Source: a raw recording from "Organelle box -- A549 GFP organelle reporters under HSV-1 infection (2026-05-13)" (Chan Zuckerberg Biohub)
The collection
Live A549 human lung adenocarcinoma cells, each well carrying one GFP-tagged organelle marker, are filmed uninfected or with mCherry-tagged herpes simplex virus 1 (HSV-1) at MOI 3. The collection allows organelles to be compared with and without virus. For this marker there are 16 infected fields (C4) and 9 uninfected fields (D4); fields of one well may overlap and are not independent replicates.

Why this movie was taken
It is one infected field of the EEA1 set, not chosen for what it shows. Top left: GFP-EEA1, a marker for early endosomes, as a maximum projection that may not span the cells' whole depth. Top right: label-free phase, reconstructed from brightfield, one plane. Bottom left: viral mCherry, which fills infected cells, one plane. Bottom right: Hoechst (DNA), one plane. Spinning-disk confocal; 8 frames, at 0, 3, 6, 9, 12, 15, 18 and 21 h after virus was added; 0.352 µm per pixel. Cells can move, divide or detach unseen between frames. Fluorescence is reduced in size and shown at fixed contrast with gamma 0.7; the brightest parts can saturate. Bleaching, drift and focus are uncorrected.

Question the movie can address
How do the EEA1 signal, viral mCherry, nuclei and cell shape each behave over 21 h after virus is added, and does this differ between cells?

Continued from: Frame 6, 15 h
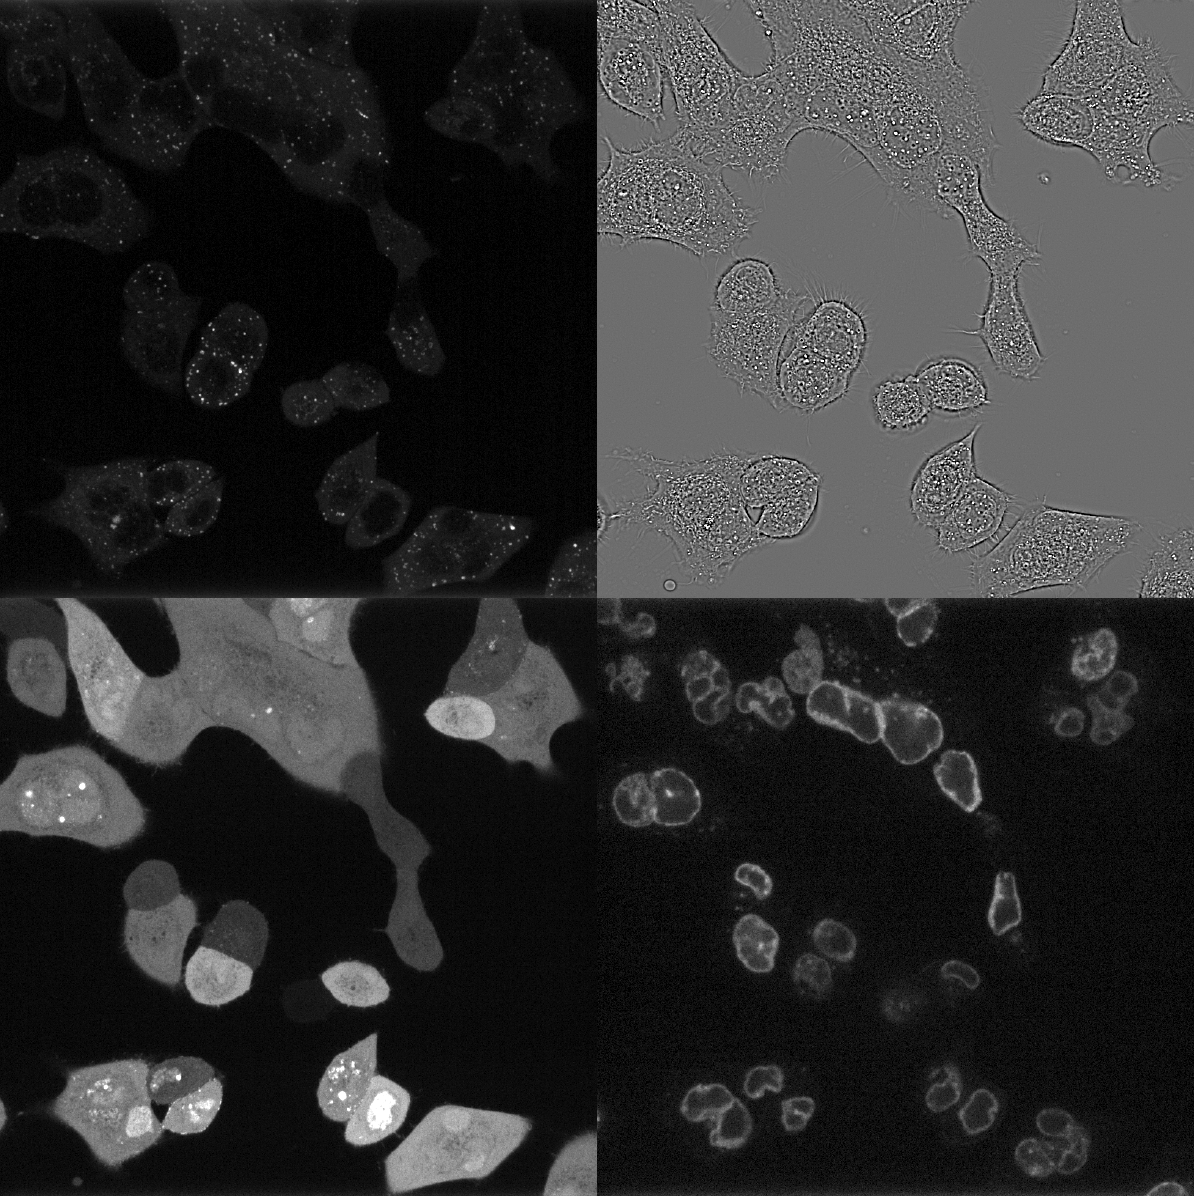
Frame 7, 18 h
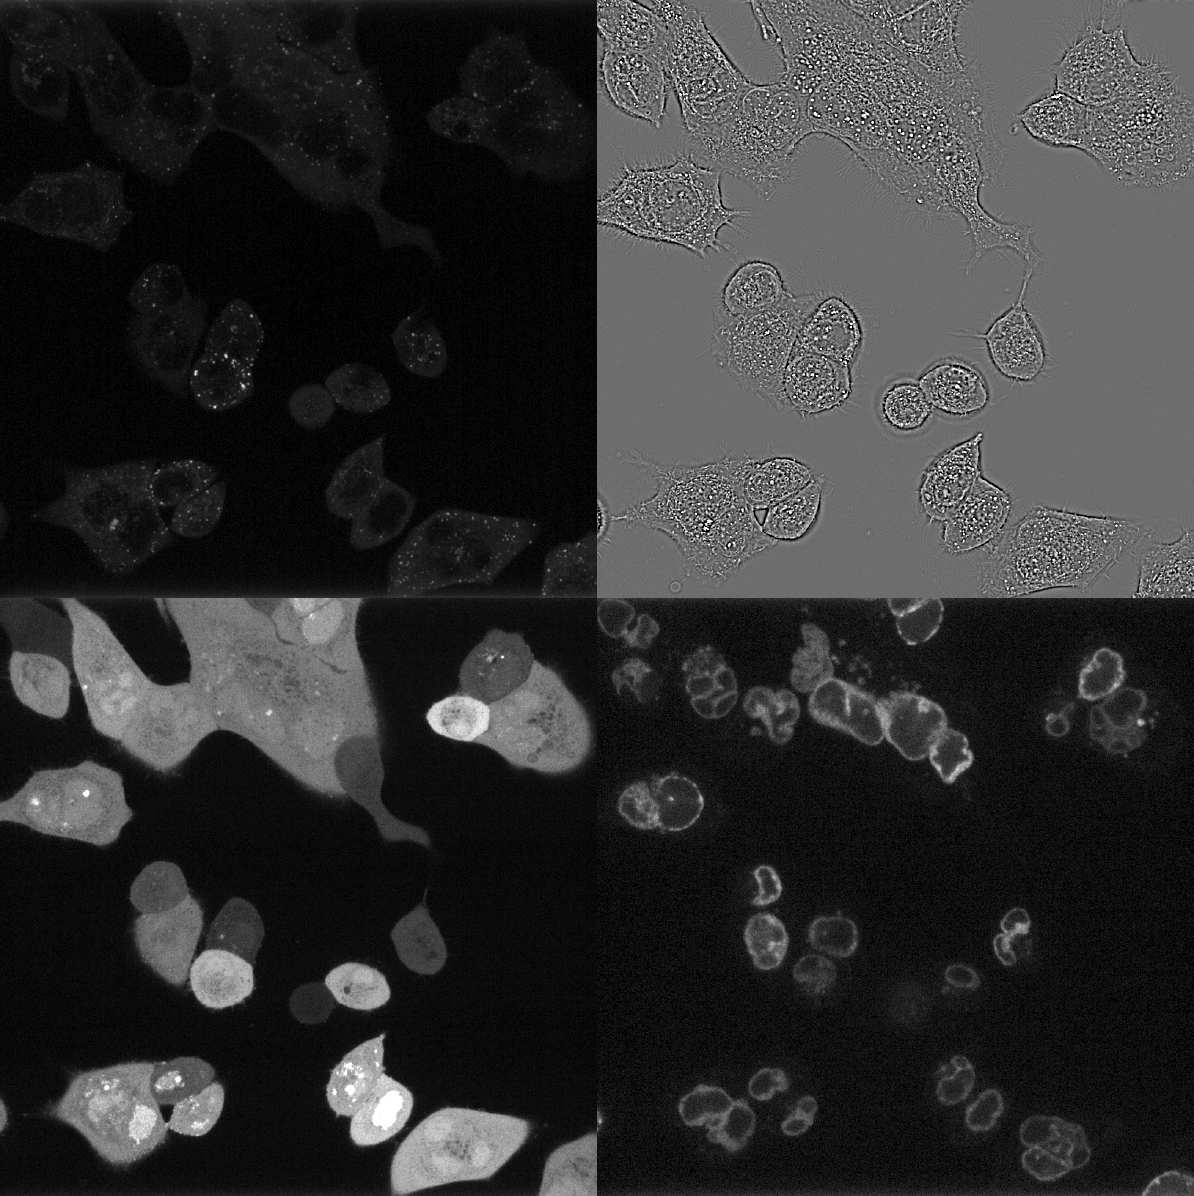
Contractile retraction is now pulling some infected cells apart. The neck and tail cells have withdrawn from each other, joined only by a thin thread. The tail has rounded with a folded nucleus, and the neck nucleus has drawn up against the broad cell. Their mCherry is now equal, but the neck reached that level by rising steadily while the tail changed little. The slender upper-left cell and its neighbour have also nearly lost their step: the bright side has levelled off while the dim side kept rising, at about the pace of a cell outside that pair. Plateauing and parallel expression explain both cases, so fusion is not required. The neck and broad cells keep a sharp step.

mCherry-excluding spaces have become more obvious in the large right-hand cell, probably vacuoles or swollen organelles. The left-edge cell has shrunk into a spiky outline.

EEA1 has dimmed further in most cells, yet the lower central cell keeps large bright puncta, and uninfected cells keep theirs, so bleaching cannot explain the loss. The formerly blebbing cell is smooth and round, with its EEA1 now mostly haze. Its mCherry has nearly tripled, so failing viability is unlikely; loss of EEA1 from endosomes fits better, though defocus could contribute.

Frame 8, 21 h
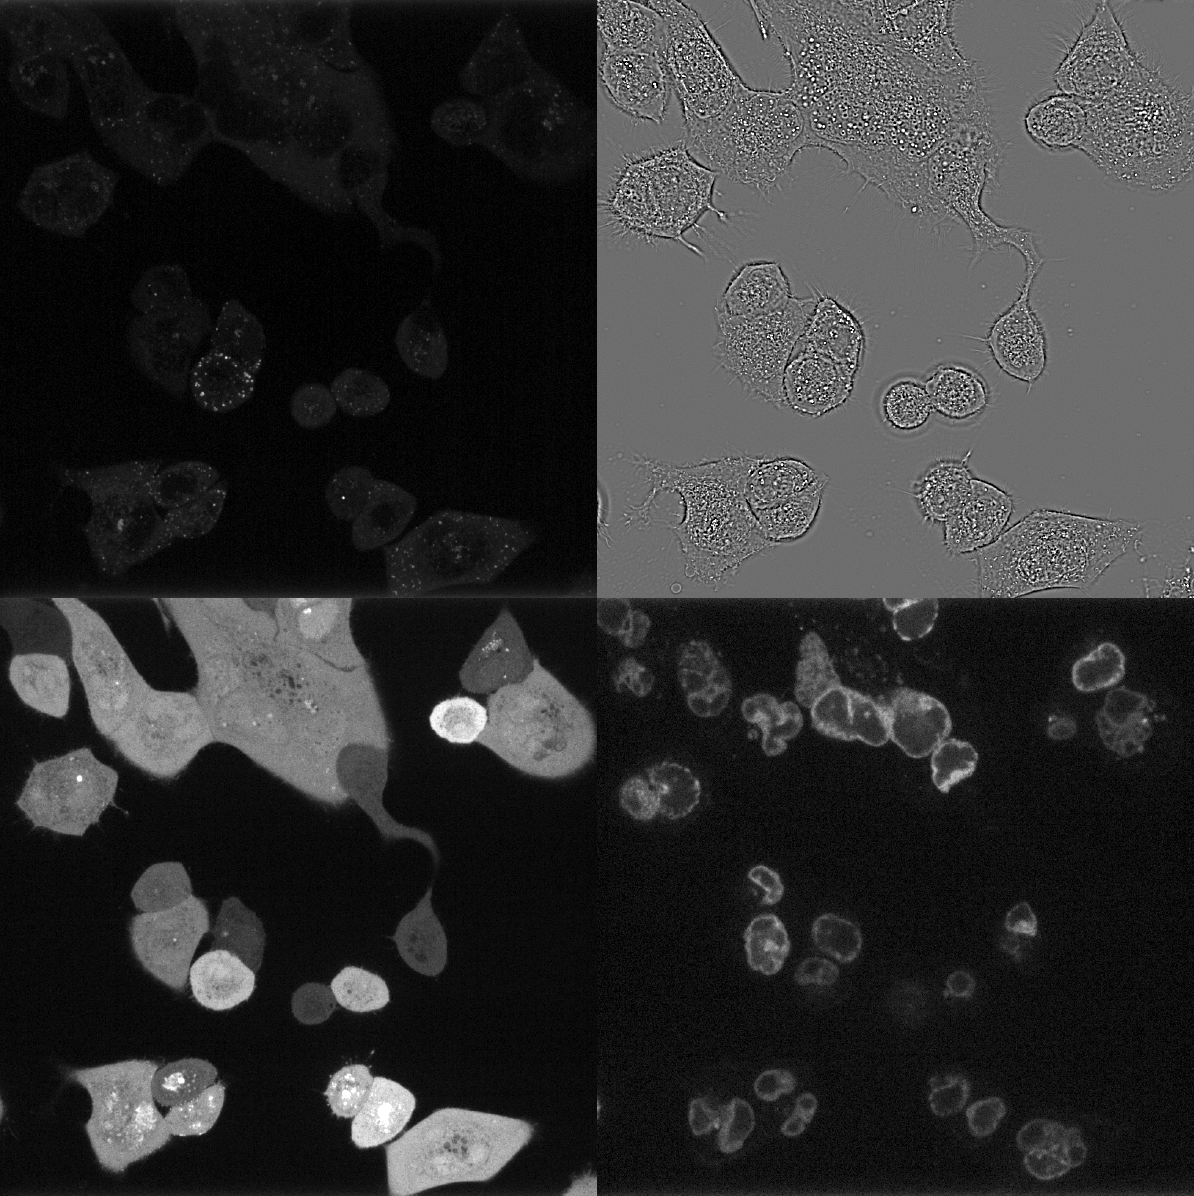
Infected cells keep contracting, yet nearly all retain mCherry, so their plasma membranes are mostly intact at 21 h despite heavily remodelled nuclei. The left-edge cell has drawn in its long process and become compact, and the pointed lower-middle cell has rounded up. The lower-left cell has pulled back, leaving retraction fibres, while the dim upper-right cell has instead extended a point.

An mCherry-filled bridge now extends between the neck and tail cells, thicker than the thread at 18 h. The neck has become about a third brighter than the tail, reversing their original order. Freely shared cytoplasm would tend to even them out, so adherent processes from separate cells are the likelier reading.

mCherry-excluding spaces have grown in the broad cell, probably vacuoles or swollen organelles. The neighbour of the pointed cell has a smaller compact mCherry mass and brighter surroundings, suggesting redistribution, although saturation hides the full change. The formerly blebbing cell has doubled its mCherry, showing that it is still expressing viral protein.

EEA1 is dimmer still in most cells, with about 13 puncta per 1000 µm² against about 68 in uninfected cells, but the lower central cell, strongly mCherry-positive, keeps bright puncta in a ring near its margin. Bleaching therefore cannot be the main cause, and endosomal loss of EEA1 is not a fixed consequence of strong viral expression.

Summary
Early endosomes recruit EEA1 through Rab5-GTP and PI3P, while HSV-1 expresses its genes and copies its DNA in the nucleus. At 0 h these A549 cells were spread, rich in EEA1 puncta and mCherry-negative. By 3 h a few showed a trace of mCherry, and many had fewer, brighter puncta and retracting margins. By 6 h the islands had broken into retracted cells, and some clearly expressed mCherry. Expression was staggered and reached nearly every cell by 12 h. Many nuclei came to confine Hoechst to rims, probably as replication compartments displaced chromatin; rimmed profiles in the broad cell at 0 h show that rims alone do not prove infection. Blebbing was reversible: three cells blebbed, at 3 h or from 6 h, and all later smoothed. The longest to bleb became mCherry-positive late and kept brightening to 21 h. From 12 to 21 h some cells rounded while others stayed spread, and the broad region respread after 6 h. EEA1 puncta fell throughout, from about 65 to 13 per 1000 µm² of cell.

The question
Yes for timing and differences between cells; cause is less certain. The mCherry time course (3, 6, 9, 12 and 21 h) shows different onsets and plateaus. Nuclear rims become widespread by 12 h, although overlap and focus limit tracking. Shape responses diverge after shared early retraction (6, 15 and 21 h). Uninfected fields stay spread and keep about 63–70 EEA1 puncta per 1000 µm² throughout, with puncta brightness falling by only about a fifth, while two other infected fields lose puncta as this one does. Retraction and EEA1 loss therefore go with infection, and bleaching cannot be the main cause, with the limit of one well for each condition. At 21 h a strongly mCherry-positive central cell keeps bright puncta while its weaker partner has fewer, so loss does not simply follow mCherry. Cytosolic haze falls by more than half, against about a quarter in uninfected cells, so release from endosomes alone does not explain the dimming; reduced synthesis of GFP-EEA1 or its degradation could add to it.

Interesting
1. Vanishing mCherry steps without clear fusion: the upper-left slender cell and its neighbour, and the neck and tail cells, come to match by 18–21 h and 18 h. The brighter side levels off rather than giving up signal, a cell outside these pairs rises at a similar pace, and the neck then overtakes the tail. Parallel expression is the simpler explanation. Confidence is moderate. Photoactivating a cytosolic protein in one cell, with and without a gB inhibitor, would test it.

2. Late mCherry-excluding spaces: these are clear in the broad, right-hand and lower-right cells by 21 h, without obvious EEA1 rims. They could be swollen late endosomes or other vacuoles. Confidence is good for the spaces, low for their identity. LAMP1, dextran and electron microscopy could identify them.

3. Retained endosomes: the lower central cell's bright EEA1 puncta, in a ring near its margin, could reflect preserved Rab5–PI3P signalling, higher GFP-EEA1 expression or focus. Confidence is moderate that it differs, low on cause. Full-depth imaging with a PI3P probe and endogenous EEA1 staining across fields would help.

